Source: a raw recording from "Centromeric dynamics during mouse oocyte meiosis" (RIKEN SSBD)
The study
Confocal time-lapses of mouse oocytes in meiosis, on SUMO, PIAS ligases, Sgo2 and PP2A at centromeres, and on centromeric cohesion.

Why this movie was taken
It is one of eight listed recordings of oocytes with dominant-negative PIAS tethered to kinetochores, four through a Rec8 fragment that is cleavable by its name and four through a non-cleavable one (nc). The two sets allow a comparison of a tether that could be cut with one that should not be. This oocyte has the cleavable version, mNeonGreen-PIAS(dn)-Rec8f-CENP-C. Left: fluorescence, green the mNeonGreen fusion, magenta H2B-mCherry (chromosomes), a maximum projection of 10 planes 2.6 µm apart, so depth is lost. Right: transmitted light, middle plane only. The field is 30 µm (0.119 µm per pixel), so only part of the cell may be visible. 145 frames, about 5.58 min apart, 0 to 803.2 min; the stage at the start is not recorded. One frame is missing and black. Whole-field jumps are probably re-centring. Images are smoothed, with gamma 0.8 and one fixed contrast per channel; a weak channel can show mostly background, and bleaching is uncorrected. No treatment times are given.

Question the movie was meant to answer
Where is the fusion over time, and how do the chromosomes behave in an oocyte carrying the cleavable tether?

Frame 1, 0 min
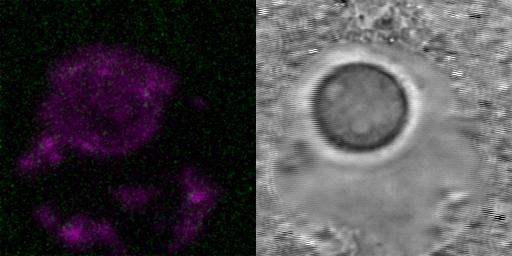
The oocyte is still in prophase I arrest. Its nucleus, the germinal vesicle, is intact and about 25 µm across, smooth against the granular cytoplasm, and holds one large round nucleolus about 11 µm wide. H2B-mCherry shows uncondensed chromatin forming a shell around the nucleolus, with further patches elsewhere in the nucleus. This resembles the surrounded-nucleolus state, which in other work marks fully grown, meiotically competent oocytes.

On resumption, such oocytes normally dissolve the nuclear envelope, condense their bivalents and align them on a spindle. Separase then cuts Rec8 cohesin along the arms, separating homologs, while Sgo2-PP2A keeps centromeric Rec8 dephosphorylated and uncut, so sister chromatids stay paired until meiosis II.

Here, CENP-C should carry the dominant-negative PIAS to kinetochores, where it presumably blocks local SUMO ligase activity. The Rec8 fragment lies between the two, so a separase cut should free mNeonGreen-PIAS(dn) from CENP-C. Loss of kinetochore signal near anaphase I would fit cleavage, although bleaching or dispersal must be considered.

For now, the fusion is barely above background. A few faint specks overlap chromatin, but they cannot be assigned to centromeres; expression may still be low, or the protein dispersed.

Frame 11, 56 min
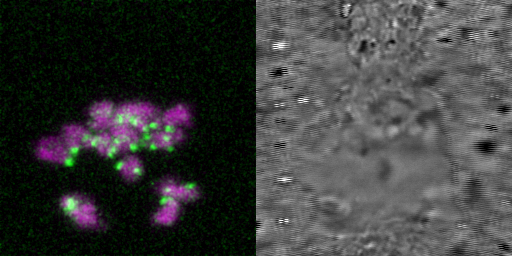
The oocyte has resumed meiosis and entered prometaphase I. The nucleolus was still intact at 22 min but had disassembled by 28 min, leaving its chromatin shell collapsed into a cluster. Granular cytoplasm then closed in on the shrinking clear nuclear area, so the envelope probably broke down between about 22 and 33 min, as expected when CDK1 activity rises. H2B-mCherry brightens as chromatin compacts, and by 56 min the masses resolve into stubby bivalents, mostly in one group with a few apart.

The fusion was undetectable on chromatin at 28 min, yet already marked discrete foci by 33 min, which kept brightening until about 61 min. The foci lie at chromosome edges, and one separate bivalent carries two on opposite sides, fitting homologous kinetochores on telocentric mouse chromosomes. Such rapid loading suggests that an existing, dispersed cytoplasmic pool gained access when the envelope opened; cell-cycle-regulated CENP-C binding is an alternative. The tether therefore appears in place and uncut. No metaphase plate has formed.

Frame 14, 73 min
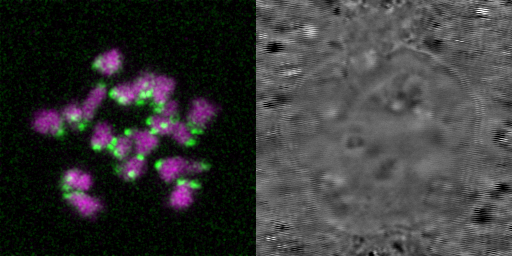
The oocyte is still in early prometaphase I, and its bivalents are now moving apart into individual chromosomes. The compact group opened steadily, first distinctly at 61 min, and by 73 min H2B-mCherry shows bivalents scattered around a mostly chromosome-free gap, spanning about 20 µm. In other work on mouse oocytes, chromosomes are pushed outward onto a growing ball of microtubules before forming an equatorial belt. That probably happens here: many peripheral bivalents turn their kinetochore foci inward and their arms outward, as arm-directed ejection would produce. Microtubules are unlabelled, however, and projection hides depth.

The clear region is again broad, about 23 µm across with a curved rim, so the earlier shrinkage did not continue. Organelles may be excluded from the assembling spindle.

The fusion remains concentrated at discrete kinetochore foci. Some look paired, probably through better separation or rotation. No loss suggests cleavage, as expected before separase activation.

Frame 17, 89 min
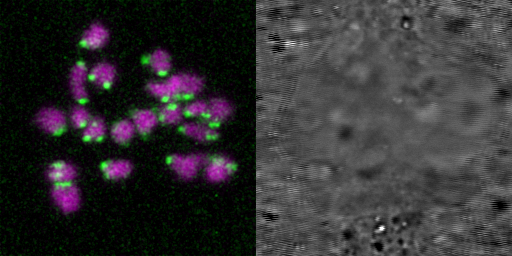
The oocyte remains in early prometaphase I, and its bivalents continue to separate without yet forming an equatorial belt or plate. H2B-mCherry shows a slightly wider spread, about 23 µm. A bivalent that emerged from the upper group by 84 min now lies alone, with two kinetochore foci on one side. Neighbours also carry both foci on the same side, so their homologs do not look bioriented, though projection could mislead. One slender bivalent has foci at opposite ends about 4 µm apart, but was already elongated at 73 min, so new spindle tension need not explain it.

The inward-facing kinetochore pattern is now less consistent, weakening the simple outward-ejection reading. Two adjoining chromatin masses keep their foci at their shared border, suggesting persistent association near centromeres.

The rim of the clear region faded, perhaps as envelope remnants dispersed, or because the focal plane shifted. Most fusion foci remain bright; weaker ones on central bivalents probably reflect depth sampling, not cleavage.

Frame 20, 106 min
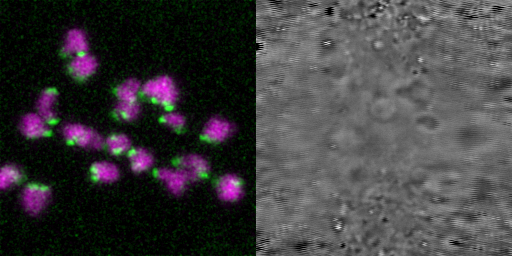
The oocyte is still in prometaphase I, and its bivalents keep dispersing and changing partners rather than congressing. H2B-mCherry now spans at least 28 µm, with one bivalent cut by the field edge. Outlying chromosomes moved in opposite directions, so drift alone cannot explain this. Growth of the microtubule ball and motor-driven sliding along it probably drive the spread.

The pair that shared a kinetochore-rich border at 89 min began parting by 95 min and now lies clearly apart. This corrects my suggestion of persistent association: that contact was temporary. Two other bivalents have meanwhile come together, at least in projection. Several still carry both foci on one side, arguing against general biorientation, while the slender bivalent keeps foci at opposite ends about 3.5 µm apart. Some central bivalents now form a loose oblique row, possibly an early belt, but not a plate.

Fusion foci remain strong. Those on central bivalents, faint at 89 min, are bright again, supporting depth sampling rather than cleavage.

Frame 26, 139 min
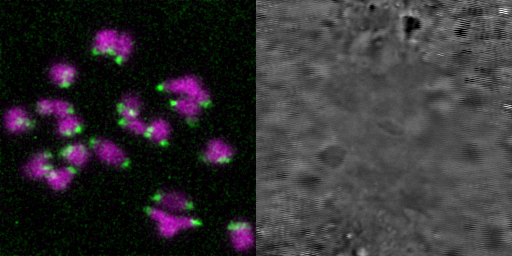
The oocyte is still in prometaphase I, but some bivalents now seem to feel opposing pulls on their homologous kinetochores. Near one side of the group, two neighbours have held fusion foci at opposite ends since 112 min. One is drawn into a triangle, its two kinetochore corners about 5.5 µm apart and its arms bulging sideways; this persistent shape suggests tension across chiasmata. A central bivalent became similarly elongated by about 128 min, with a distinct focus at its far end. Their roughly similar axes may reflect an emerging spindle axis, although microtubules are unlabelled.

Other bivalents lag: several outer ones still carry both foci on the side facing the group, consistent with arms pushed outward. Attachment therefore appears to be maturing unevenly.

The loose row I called a possible early belt had broken up by 112 min, so it was transient. Bivalents still fill the field without a plate. The fusion stays bright at kinetochores and homologs have not separated, so there is no sign of separase cleavage.

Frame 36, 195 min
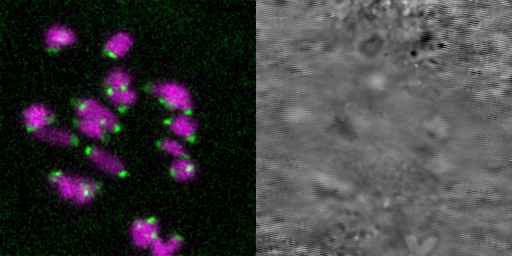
Opposing pulls on homologous kinetochores are spreading to more bivalents, and the oocyte appears to be gaining a common spindle axis, though it remains in prometaphase I. By 195 min the slender central bivalent and several on both sides of the group carry fusion foci at opposite ends along similar oblique lines. This supports the earlier axis suggestion, although microtubules are unlabelled.

The two stretched neighbours behaved differently. One left the other after 151 min and moved into the group, about 9 µm away by 167 min, while its kinetochore separation grew from roughly 4 to 5 µm, as a bioriented bivalent under tension might do. The triangular one stayed peripheral, and its kinetochore corners drew closer, to about 4 µm by 184 min; weaker pulling or tilting in depth could explain this.

Two outlying bivalents still keep their foci on the side facing the group, so biorientation is incomplete and no plate exists. Kinetochore fusion remains bright and homologs stay joined, giving no sign of separase cleavage.

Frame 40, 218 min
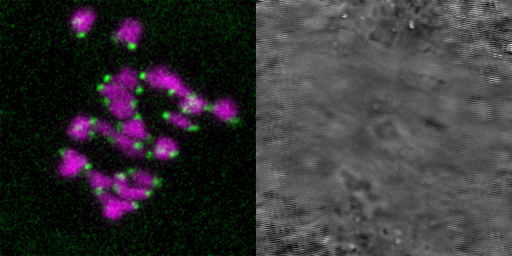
The bivalents are beginning to gather across the emerging spindle axis, so congression appears to be under way in prometaphase I. Several central bivalents separated and lined up side by side by 201-212 min. By 218 min the upper part of this file carries kinetochore foci along both flanks, about 4 µm apart. Matching opposite pulls on homologs would produce this, and it is better evidence for an equatorial belt than the row at 106 min, which lacked such order but also broke up.

The outlying lower bivalents joined the group, closing from about 10 to 5 µm from its nearest members by 206 min and then packing against them. Kinetochore motors or microtubule-driven sliding probably carried them. The two outliers at the opposite end remain apart, with their foci facing the group, so alignment is uneven and there is no compact plate.

The fusion stays bright at kinetochores and homologs remain joined, arguing against separase cleavage so far.

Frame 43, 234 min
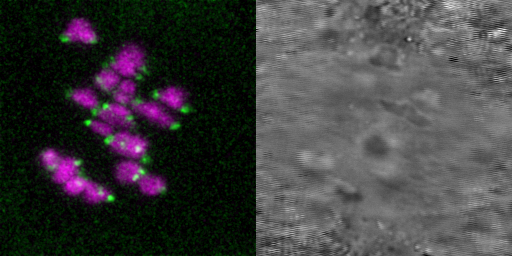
The oocyte is still in prometaphase I. Opposing pulls on homologous kinetochores are becoming more regular, but congression remains uneven. By 229 min several bivalents lie roughly parallel with fusion foci at opposite ends, and at 234 min one in the main group is stretched about 5 µm along this shared oblique axis. That strengthens the case for a common spindle axis and for tension across chiasmata.

The outlying bivalent on one flank moved inward, and one of the two far outliers reached the main group by 234 min, probably through kinetochore motors or microtubule sliding. The other outlier has become triangular, its foci about 3.5 µm apart at the corners facing the group, suggesting that its kinetochores are now pulled apart sideways.

The lower end of the belt is not holding: its bivalents regrouped, and four chromatin masses now form a separate row along the axis rather than across it. The file at 218 min was therefore only a provisional belt. Bright kinetochore fusion and joined homologs still give no sign of cleavage.

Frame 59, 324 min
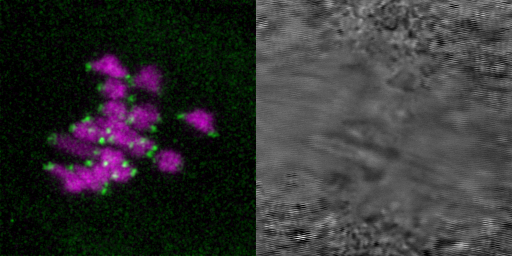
The oocyte is still in prometaphase I, but its bivalents are now building a real, though ragged, equatorial belt. The remaining far outlier had joined the group by 251 min. The lower row was absorbed only after reversals: at 284 min one bivalent lay about 11 µm from the belt toward one pole, and none remained on that side by 296 min. From then most bivalents stack across the shared axis, the group shortening from about 22 to 16 µm. Many carry fusion foci at opposite ends, as opposing pulls on homologous kinetochores would produce. The clear zone has faint streaks along this axis and granular cytoplasm on either side, supporting a barrel-like spindle.

Congression is incomplete: two bivalents stood apart toward the other pole by 296 min. One neared the belt by 324 min. The other remains about 10 µm from its middle, yet its foci lie 4 µm apart along the axis. It may be under tension but off-centre, through unequal pulling or faulty attachment; opposite foci alone do not prove biorientation.

The strongest foci remain bright and homologs stay joined. Summed over all chromosomes, however, the fusion signal has slid to less than half its level at 112-139 min, while a faint haze has grown in the cytoplasm. A slow loss before homologs part fits bleaching or gradual unloading better than separase cleavage.

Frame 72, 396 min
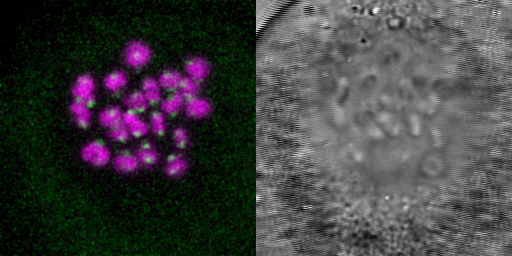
The oocyte appears to have brought its bivalents into a ragged metaphase I plate, which then turned to face us. The far outlier was back beside the group by 335 min, so any unequal pull or faulty attachment was temporary. By 346-357 min most bivalents packed into an oblique belt, with fusion foci along both flanks and the longest bivalents stretched along the spindle axis. A few still stood slightly apart through 385 min.

By 396 min H2B-mCherry resolves about 20 bodies, close to the 20 bivalents of a mouse oocyte, across a disc about 16 µm wide. This matches the belt's former length, and the clear zone became rounder, so tilting of the spindle or the whole oocyte explains the spread better than dispersal.

The fusion foci are weaker and now overlap chromatin. End-on viewing explains the overlap, but not all the weakening: the foci were already about a fifth dimmer at 357-385 min than at 335-351 min, while the belt was still seen from the side. Bleaching or slow unloading from kinetochores is more likely, and early cleavage cannot be excluded. Homolog separation along the viewing axis would also be hidden, although nothing shows it.

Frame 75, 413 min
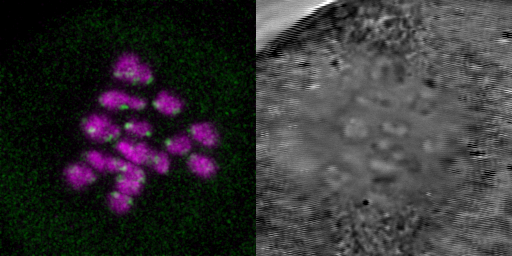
The spindle appears to have tilted back toward a side view, showing that its bivalents are still unevenly aligned. The disc persisted at 402 min, but by 407 min many central bivalents lay parallel across the field, several with fusion foci at opposite ends. A clear zone now extends along the same direction between granular cytoplasm, as expected for a spindle axis, although microtubules are unlabelled.

A flat plate seen edge-on should form a narrow band. Instead, bivalents remain about 18 µm apart along this axis, including several displaced toward one side. Oblique viewing could add to the spread, but my ragged metaphase plate at 396 min now looks premature; the oocyte is probably still in late prometaphase I. Unequal kinetochore pulling or unstable attachments could keep bivalents off-centre.

Foci can again be placed at chromosome ends, including a central pair about 2.5 µm apart, but returning to a side view did not brighten them; they are slightly weaker than at 396 min. The decline is therefore mainly gradual, as bleaching or slow unloading would give. Oocytes of the same study carrying the non-cleavable tether also dim before anaphase, so cleavage is not needed to explain it. No coordinated homolog separation is visible.

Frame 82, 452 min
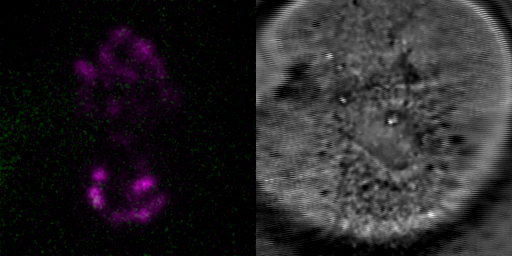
The oocyte has entered anaphase I: its homologs parted between 430 and 435 min. At 430 min bivalents were still joined in a ragged belt, stretched along the spindle axis with sharp foci, and at least one lay off-centre. By 435 min slender chromosomes formed two groups about 15 µm apart, two of them trailing one group. Mouse oocytes are known to tolerate a few misaligned bivalents at anaphase (PMC3898714), so the off-centre ones I read at 413 min as late prometaphase may not have blocked it.

Separase has presumably cut arm Rec8. The fusion foci, already less than half as strong as in mid-prometaphase, faded to faint poleward traces and haze on chromatin by 435 min, while H2B-mCherry dimmed only slightly. Tether cleavage would do this, but so could motion and defocus. In oocytes of the same study with the non-cleavable tether, the foci also dim as homologs separate, though less sharply in the first frame, so this drop alone does not show cleavage.

By 452 min one group curves into an arc near the cell surface, and the surface is indented beside the gap between the groups, possibly an early furrow for the polar body. The other group has dimmed, probably out of the imaged depth. At 441-452 min the cytoplasmic haze also vanishes and H2B-mCherry weakens, so fusion loss then says little. Completed cytokinesis is not evident.

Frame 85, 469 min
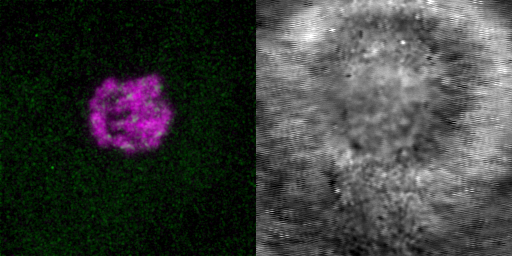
The oocyte appears to be passing from late anaphase into telophase I, with its segregated homologs packing together. At 457 min H2B-mCherry shows separate chromosomes in a disc about 10 µm across, many around its rim. By 469 min most gaps between them have closed into a nearly continuous mass of much the same width. Other work shows dyads clumping this way before the meiosis II spindle forms; falling CDK1 activity probably drives it.

Only one disc is visible, viewed roughly along the spindle axis. At 457 min it lies where the arc-shaped group lay at 452 min, within a similar cell outline, so it is probably that group turned toward us. The sister set, already dim, has probably left the imaged depth. I still cannot say whether this set belongs to the oocyte or the future polar body, or whether cytokinesis has finished.

Fusion foci are visible again once the chromosomes are well sampled in depth, at roughly half or more of their strength just before anaphase. The near-disappearance at 446-452 min was therefore partly loss of depth or focus. Whatever fusion remains may be uncut tether on CENP-C, perhaps shielded by Sgo2-PP2A, or protein that has rebound since.

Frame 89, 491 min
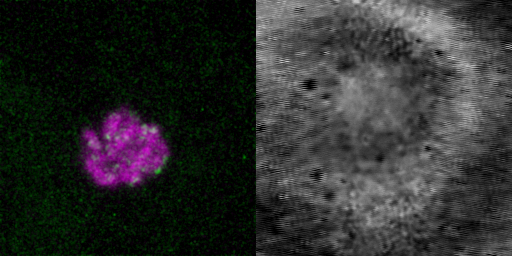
The segregated chromosomes stay tightly clumped and are probably at the telophase I to meiosis II transition. H2B-mCherry shows one mass still about 10 µm across, with its inner gaps largely filled by 480-485 min. It remains dense and knobbly, with no sign of a smooth, decondensed nucleus. That fits other work showing that oocytes skip interphase here because CDK1 activity recovers quickly. By 485-491 min a cleft about 2 µm deep opens at one edge, setting one lobe apart. This may be the first loosening as new microtubules engage the dyads, though rotation of the clump could also expose it.

The fusion foci are somewhat clearer from 480 min, with a few strong ones at the rim by 491 min. Closer packing, which stacks kinetochores in the projection, is the simplest cause: foci stand out similarly on the telophase clump in oocytes of this study with the non-cleavable tether, where regrowth after cleavage is not expected. Uncut or newly made fusion rebinding CENP-C could still add to it. No second chromosome set is visible, so the mass still cannot be assigned to oocyte or polar body.

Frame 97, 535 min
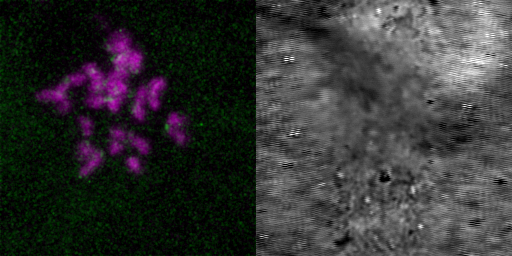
The segregated chromosomes have come apart again, so this set appears to be entering prometaphase II. H2B-mCherry still showed a compact mass at 496 min. Gaps opened through it by 508-513 min, individual bodies broke out at 519 min, and they scattered quickly to span about 18 µm by 535 min. This supports reading the earlier cleft as first loosening. New microtubules probably push and slide the chromosomes apart, although the spindle is unlabelled. Such active dispersal makes the oocyte set likelier than the polar body's, without proving it.

Several bodies are V-shaped or look like paired rods, as sister chromatids joined near their centromeres would. Only about 15 bodies resolve, so nothing shows wholesale sister separation, but overlap and limited depth prevent a reliable count.

Fusion foci were strongest at 513 min, about as bright as just before anaphase, but fell by nearly half once the chromosomes scattered by 535 min. That pattern supports packing as the main cause of the telophase brightening, and sustained reloading is not evident.

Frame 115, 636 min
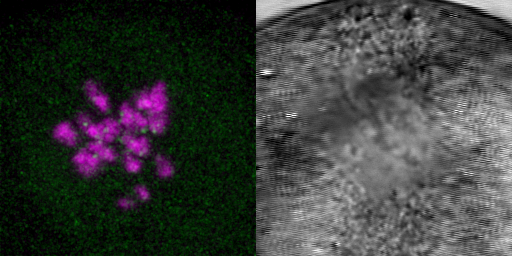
The oocyte is in prometaphase II, building a meiosis II spindle, but its chromosomes have not settled into a plate. By 569 min H2B-mCherry resolves roughly 20 bodies, many paired or rod-like. That is nearer to 20 dyads than 40 single chromatids, so centromeric cohesion probably still holds, although overlap and limited depth prevent a firm count. A dim patch of H2B-mCherry lies beyond the group from 541 to about 580 min, breaking at times into several blurred bodies. It stays fainter than the group, as the polar body's set at the limit of the imaged depth would, but outlying dyads cannot be excluded.

By 602 min the chromosomes gathered into a mass about 14 by 8 µm, beside a clear zone with fine parallel streaks, probably spindle microtubules. They had opened out again by 619-636 min. Unstable congression or spindle tilting could explain this.

The surface now in view curves broadly around granular cytoplasm, with a radius of about 35 µm, far too large for a polar body. This strongly supports assigning this set to the oocyte.

Small fusion foci persist, several clear at 636 min, so some tether remains at kinetochores without sustained reloading.

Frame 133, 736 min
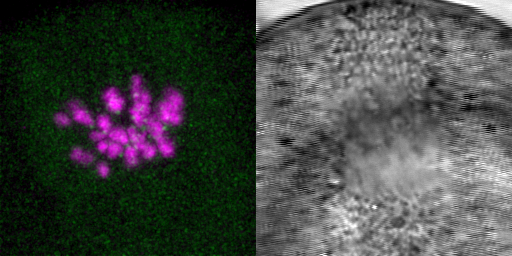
The oocyte is still in prometaphase II. Over 100 minutes its chromosomes have repeatedly approached an equatorial arrangement without holding it. Two outliers seen at 653-669 min were back beside the group by 686 min, and by 720 min most chromosomes formed a ragged band about 15 by 9 µm. Alongside it lay a clear zone with fine streaks running roughly across the band, probably spindle microtubules. By 736 min H2B-mCherry shows bodies spread out again, with several on the fringe. Unstable kinetochore attachments or spindle tilting could explain this; whether PIAS(dn) contributes cannot be judged from one oocyte.

At 720 min, long chromosome arms projected from the band to one side, with fusion foci mostly nearer their bases, as outward-pushed arms with kinetochores in the band would look. Roughly 20 bodies remain resolvable, so wholesale sister separation is not evident, though a few small ones could be single chromatids or tilted dyads. Weak foci persist with no clear gain, consistent with a small retained pool of tether.

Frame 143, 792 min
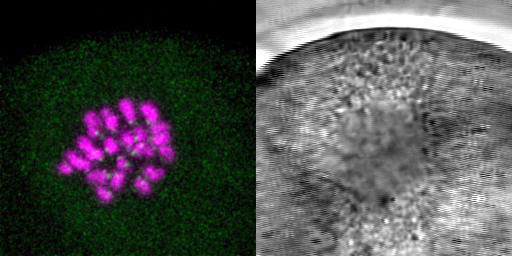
The oocyte remains in meiosis II and is probably in late prometaphase, with its chromosomes regrouped into a rosette. By 764 min they partly encircled a gap. At 792 min H2B-mCherry shows many outer chromosomes pointing radially, several with fusion foci at their inner ends. Kinetochores held at the spindle, with arms pushed outward, would produce this arrangement. The group is compact, about 14 by 12 µm, and the clear zone beside it looks rounder, so we probably see the spindle nearly end-on. Some of the spreading I read at 736 min as a lost band may therefore have been tilt.

Alignment is still being corrected: one outlier at 775-781 min and another at 781 min, each about 3-5 µm from its neighbour, were back with the group by 792 min, probably through kinetochore motors.

Roughly 20 bodies remain, with no coordinated sister separation, fitting preserved centromeric cohesion. Weak kinetochore foci persist without sustained gain, suggesting that a small tether pool survived anaphase I or rebound.

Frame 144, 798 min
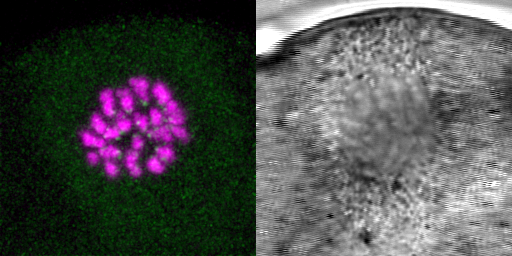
The oocyte is tightening its meiosis II chromosomes into a rounder rosette, consistent with late prometaphase or early metaphase II seen nearly end-on. After allowing for the whole-field shift, most chromosomes keep their places. The main change is at one side, where a small lobe beyond an elongated neighbour appears to have moved about 2 µm around and inward, leaving a group about 13 by 12 µm. Kinetochore motors or microtubule pulling probably drew it in; a slight tilt could also contribute.

Several fusion foci still sit at the inner ends of outer chromosomes, around the central gap, supporting kinetochores held at the spindle with arms outward. The adjoining clear zone stays round. True alignment and biorientation along the viewing axis cannot be judged.

Roughly 20 H2B-mCherry bodies remain, with no coordinated sister separation. The weak foci show no convincing gain or loss, so the small kinetochore pool seems stable.

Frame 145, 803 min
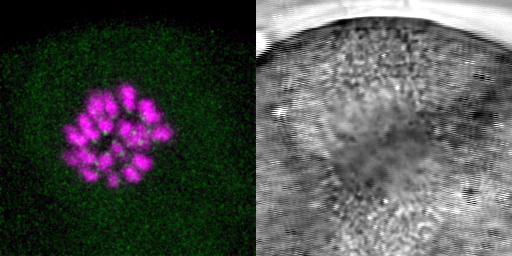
The oocyte ends the recording in late prometaphase or early metaphase II, holding its rosette while individual chromosomes still adjust. After the whole-field shift is removed, several have moved only about 1 µm. One lobe has parted from its small outer neighbour, probably through kinetochore pulling or slight tilting. The group remains about 13 by 12 µm around its central gap, so the tightening I described at 798 min did not continue.

H2B-mCherry still resolves roughly 20 bodies with no coordinated sister separation, suggesting that centromeric cohesion has survived. Mouse oocytes normally arrest at metaphase II until fertilisation, but the movie ends too early to show a stable arrest.

Weak fusion foci persist, several at inner chromosome ends. Overall, the tether loaded strongly at kinetochores in early prometaphase I, faded gradually to less than half before anaphase, dropped further as homologs parted, and left a small pool in meiosis II. Oocytes of the same study with the non-cleavable tether fade in much the same way, so this time course does not establish cleavage, nor any effect of PIAS(dn).

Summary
A mouse oocyte resumes meiosis from prophase arrest, separates homologs in meiosis I and should keep sister chromatids paired into meiosis II. Here the nuclear envelope probably broke down at 22-33 min. Chromatin condensed into bivalents, and the fusion appeared at kinetochore foci by 33 min. The bivalents scattered, probably on growing microtubules, and by 139 min some were stretched between opposite foci. Congression was slow and reversible: a ragged belt formed at 296-357 min, was seen face-on at 396 min, and still had off-centre members at 413-430 min.

Homologs separated between 430 and 435 min, presumably through separase. The visible set clumped by 469-496 min without an obvious interphase nucleus, then dispersed into prometaphase II by 535 min. It gathered and spread several times, ending as a rosette of roughly 20 bodies at 792-803 min, with no coordinated sister separation. The broad cell surface supports this being the oocyte's set. Polar body completion was not seen, nor a stable metaphase II arrest.

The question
This movie answers the question partly. The fusion sits in bright kinetochore foci from 33 min, strongest at about 70-140 min. The foci then fade gradually, to less than half by 413-430 min, before any homolog separates. They halve again as homologs part at 430-435 min, almost vanish at 446-452 min when the chromosomes leave good depth, and are visible again from 457 min. Weak foci remain through 803 min. A sharp drop at anaphase is what cleavage predicts, but two other cleavable and three non-cleavable oocytes of this study give overlapping results: from just before anaphase to telophase, foci kept about 55-90% of their strength with the cleavable tether and 60-75% with the non-cleavable one. Kinetochore brightness alone therefore does not show cleavage; bleaching, unloading, defocus and packing all contribute. The chromosomes completed homolog separation and entered meiosis II, apparently as dyads. Without an oocyte lacking PIAS(dn), no effect on alignment or cohesion is established.

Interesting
1. Weak kinetochore foci persisted into meiosis II, several at inner chromosome ends at 803 min. Sgo2-PP2A might shield some tether, uncut or new fusion might rebind, or little may have been cut, since the non-cleavable tether also ends weak. Persistence is fairly certain, the cause is not. Photobleach the foci after anaphase, block translation, or deplete Sgo2.

2. A diffuse fusion-channel haze grows in the cytoplasm from about 190 min, long before homologs separate, while the kinetochore signal falls, and at 803 min it stops at the cell edge. It could be unloaded or newly made fusion, or autofluorescence; haze also rises with the non-cleavable tether, so it cannot report cleavage. I am confident it is cytoplasmic, not of its source. Compare uninjected oocytes and follow cleavage by immunoblot or a two-colour tether.

3. Anaphase I began within 6 min of a belt that still had an off-centre bivalent. The spindle checkpoint may tolerate misalignment, as known in mouse oocytes (PMC3898714), or the tether may weaken it. The timing is clear, but tilt makes the misalignment moderately certain. Image Mad2 and microtubules with a PIAS mutant control, and count chromosomes in metaphase II.

